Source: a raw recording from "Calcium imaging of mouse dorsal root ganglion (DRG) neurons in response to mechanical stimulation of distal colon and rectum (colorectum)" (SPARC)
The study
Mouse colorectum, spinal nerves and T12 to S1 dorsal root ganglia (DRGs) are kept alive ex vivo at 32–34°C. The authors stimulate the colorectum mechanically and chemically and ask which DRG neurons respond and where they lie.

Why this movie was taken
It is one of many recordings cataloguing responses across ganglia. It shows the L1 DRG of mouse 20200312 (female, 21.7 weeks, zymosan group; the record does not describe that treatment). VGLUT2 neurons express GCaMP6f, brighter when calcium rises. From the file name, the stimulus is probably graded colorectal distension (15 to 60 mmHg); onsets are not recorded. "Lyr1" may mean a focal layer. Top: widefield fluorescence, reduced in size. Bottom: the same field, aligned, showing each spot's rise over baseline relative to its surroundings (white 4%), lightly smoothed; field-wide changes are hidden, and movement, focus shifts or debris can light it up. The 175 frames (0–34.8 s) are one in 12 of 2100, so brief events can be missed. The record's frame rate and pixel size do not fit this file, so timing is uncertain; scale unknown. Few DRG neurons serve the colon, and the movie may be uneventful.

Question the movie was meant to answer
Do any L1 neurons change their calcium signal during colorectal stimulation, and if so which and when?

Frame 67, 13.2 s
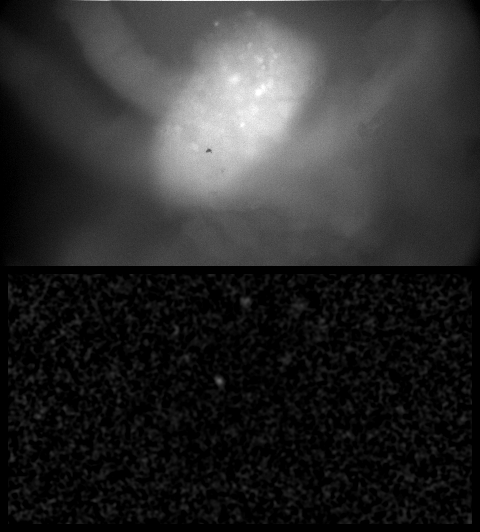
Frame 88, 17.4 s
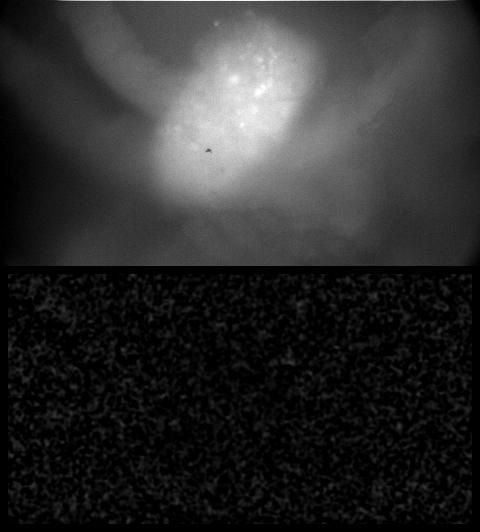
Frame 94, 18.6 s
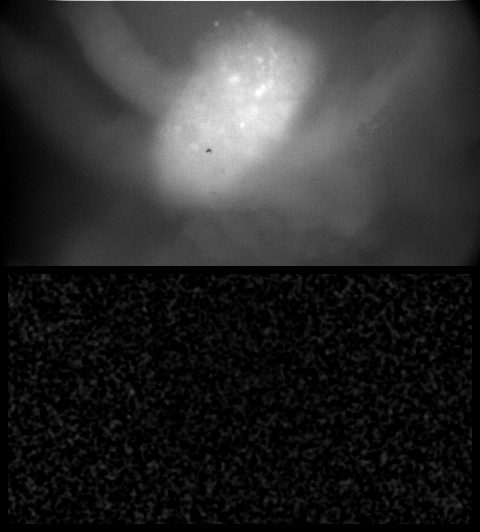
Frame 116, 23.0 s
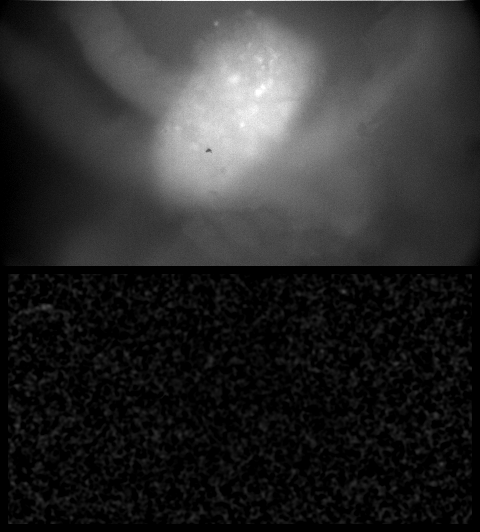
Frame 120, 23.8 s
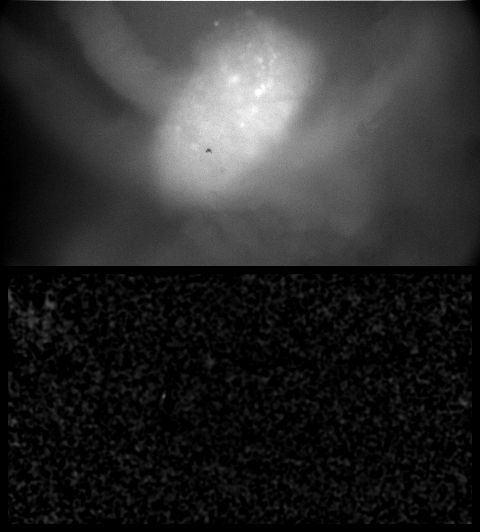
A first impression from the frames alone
One neuron's bursts fall inside three successive ganglion displacements, with delay shortening and signal growing at the last. Seen: the same soma-sized site flashes at about 13.2, 15.0 and 16.4 s, then 19.4, 21.2 and 22.4 s, then gives its largest rise from about 25.2 s. By the notes, the ganglion shifts near 12.2, 18.6 and 25.2 s, so the first flash follows by about 1.0, 0.8 and 0.4 s or less. The site is not reported active after the first shift near 6 s. Known: a stretch afferent above threshold should fire sooner and harder as distension rises. Inference: this could be a graded response with a threshold above the first step. Against it, the neuron also flashed near 2.0 and 3.4 s, before any shift, and the pressure times are unknown.

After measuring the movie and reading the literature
Gut-linked neuron responds to the strongest stretch
One spot in a mouse sensory ganglion brightened during what was probably the strongest gut-stretch step in 2 of 2 recordings, but its tidy flashing in the weaker steps appeared in only 1 of 2, so a graded stretch code is not established.

A gut stretch sensor should stay quiet below its threshold, then fire sooner and faster as pressure rises. The first reader thought one L1 neuron did this. The sequence is real in this movie, but in the only other distension recording of the ganglion the graded part fails; what repeats (2 of 2) is a response to the last step. No pressure log or unstimulated recording exists, so cause is untested.

The spot flashes at 2.0 and 3.2 s; at 13.2, 15.0 and 16.4 s; at 19.2, 21.0 and 22.2 s; then climbs through closely spaced peaks to 6.0% at 26.8 s. The ganglion shifts at 12.2-17.2, 18.6-23.6 and 25.2-30.0 s. An S1 recording with strong movement shows four similarly spaced on/off pairs, and the laboratory's protocol is 5-s steps of 15, 30, 45 and 60 mmHg. I infer steps 2, 3 and 4; step 1, near 5.8 s, is barely visible.

Seven of nine event onsets fall in steps 2-4; two precede all steps (p=0.006, or 0.017 allowing for choice of steps). Steps 2-3 alone give p=0.26, or 0.021 once step 4 is removed. They are equal in size, and only step 4's delay is clearly shorter (0.2 against 0.6-1.0 s).

In the second recording, a site within 0.5 px bursts by 5.6 s, probably before step 1, ignores step 2 and fires late in step 3; steps 2-3 give p=0.77 there and 0.098 jointly. Step 4 repeats: joint p=0.0007, with 0 and 1 of 388 random spots as large. The burst fades early in the main movie (3.27 to 0.36%) but not in the second (2.00 to 2.48%), so I do not claim adaptation. The second spot is wider and could be another, stacked cell.

Could processing have made this? The raw, unregistered trace shows the same events, and the return shift at 30.0 s lights nothing. Keeping one frame in 12 does distort flash heights, hides spikes and limits delays, and three diffuse patches also brighten in these steps, unexplained. Tissue motion did not rise before flashes, so contraction is no better supported than spontaneous firing. Firing during shear is only suggestive (p=0.09).

My reading: one probable mechanosensitive afferent with a strongest-step response plus irregular firing. The nearest paper, PMC7991386, already defines high-threshold muscular afferents by this protocol. What remains is one site behaving differently in two runs: a caution about single-run classification, not a finding.

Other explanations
1. True high-threshold muscular afferent, silent at 15 and responding at 30, 45 and 60 mmHg (about 15%). For: silence in step 1 and gaps of the main movie; steps 2-3 p=0.021 with step 4 removed. Against: fails in Lyr2_2d (p=0.77), pre-step flashes, steps 2 and 3 indistinguishable. Would be rescued if the Lyr2 site were another cell.

2. Irregular ongoing or contraction-driven firing that coincides with steps 2-3, plus a step-4 response (about 60%; the best explanation). For: off-step activity in both distension movies. Against: clean silence in the gaps and after step 4 in the main movie. The contraction part failed its one available test: tissue motion in the second before events is not raised (p=0.36 main, 0.75 Lyr2_2d). Image motion is a poor proxy for gut contraction, so this is weak evidence against it; simple spontaneous firing serves equally well.

3. Ongoing bursting unrelated to distension throughout (about 15%). For: bursts off-stimulus; site and windows chosen after the fact. Against: joint step-4 p=0.0007.

4. Movement, focus or processing artefact (about 3%). Against: registered and unregistered raw traces agree; the opposite shift of similar size at 30.0 s lights nothing in the main movie; 388 random spots processed the same way. For caution: the large shift coincides with step 4; random-spot step-4 effects correlate weakly across movies (r=0.19); diffuse patches at (318,72), (310,53) and (169,150) also rise in steps 2-4 (p=0.006-0.029) and were not resolved.

5. Two stacked cells sharing one position (about 10%, overlapping the others). For: centroid wander about 1 px, wider Lyr2 spot (10.4 against 6.7 px).

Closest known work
Nearest: PMC7991386 (opened): same method, preparation and protocol, and thoracolumbar ganglia (T12-L2); defines the HT-muscular class that the first reader's account matches. Differs: passages read contain no per-step delays, no repeat of one cell across two distension runs, no pre-stimulus firing. Left as new: only this one site's unequal behaviour between two runs, and that rests on the two planes showing one cell.

PMC6513768 (opened): same protocol in L5-S1; HT-muscular afferents 18.2% of L6 afferents. Says colorectal afferents fire only a few spikes at threshold, one spike usually gives over 3% dF/F, and transients sum above 0.5 Hz; this fits single flashes and a summed burst.

PMC6288476 (opened, review): high-threshold splanchnic serosal and mesenteric afferents; muscular afferents also respond to contraction; muscular/mucosal afferents said to be absent from the splanchnic path. PMC7991386 reports no difference in class proportions between thoracolumbar and lumbosacral ganglia.

PMC5739434 (abstract only): bladder afferents and transient contractions in rat; an analogy only.

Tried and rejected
Movement or focus as the source: rejected. Noise: rejected against 300 and 388 random spots. Contraction, read from tissue motion before events: no rise. Simultaneous recording of Lyr1 and Lyr2: not supported; motion correlation peaks at 0.55 at a lag of 2 frames, trace correlation at 0.20. Locking of flashes to shear pulsation: no matching spectral peak, with motion sampled at only 5 Hz. Firing confined to shear: p=0.09 with motion-defined windows; only a window fitted to the firing gives 0.017, so not claimed. Shortening from step 2 to 3 and adaptation within step 4: not accepted. Not tried: full-rate data, pressure logs (not available), the unopened movies.

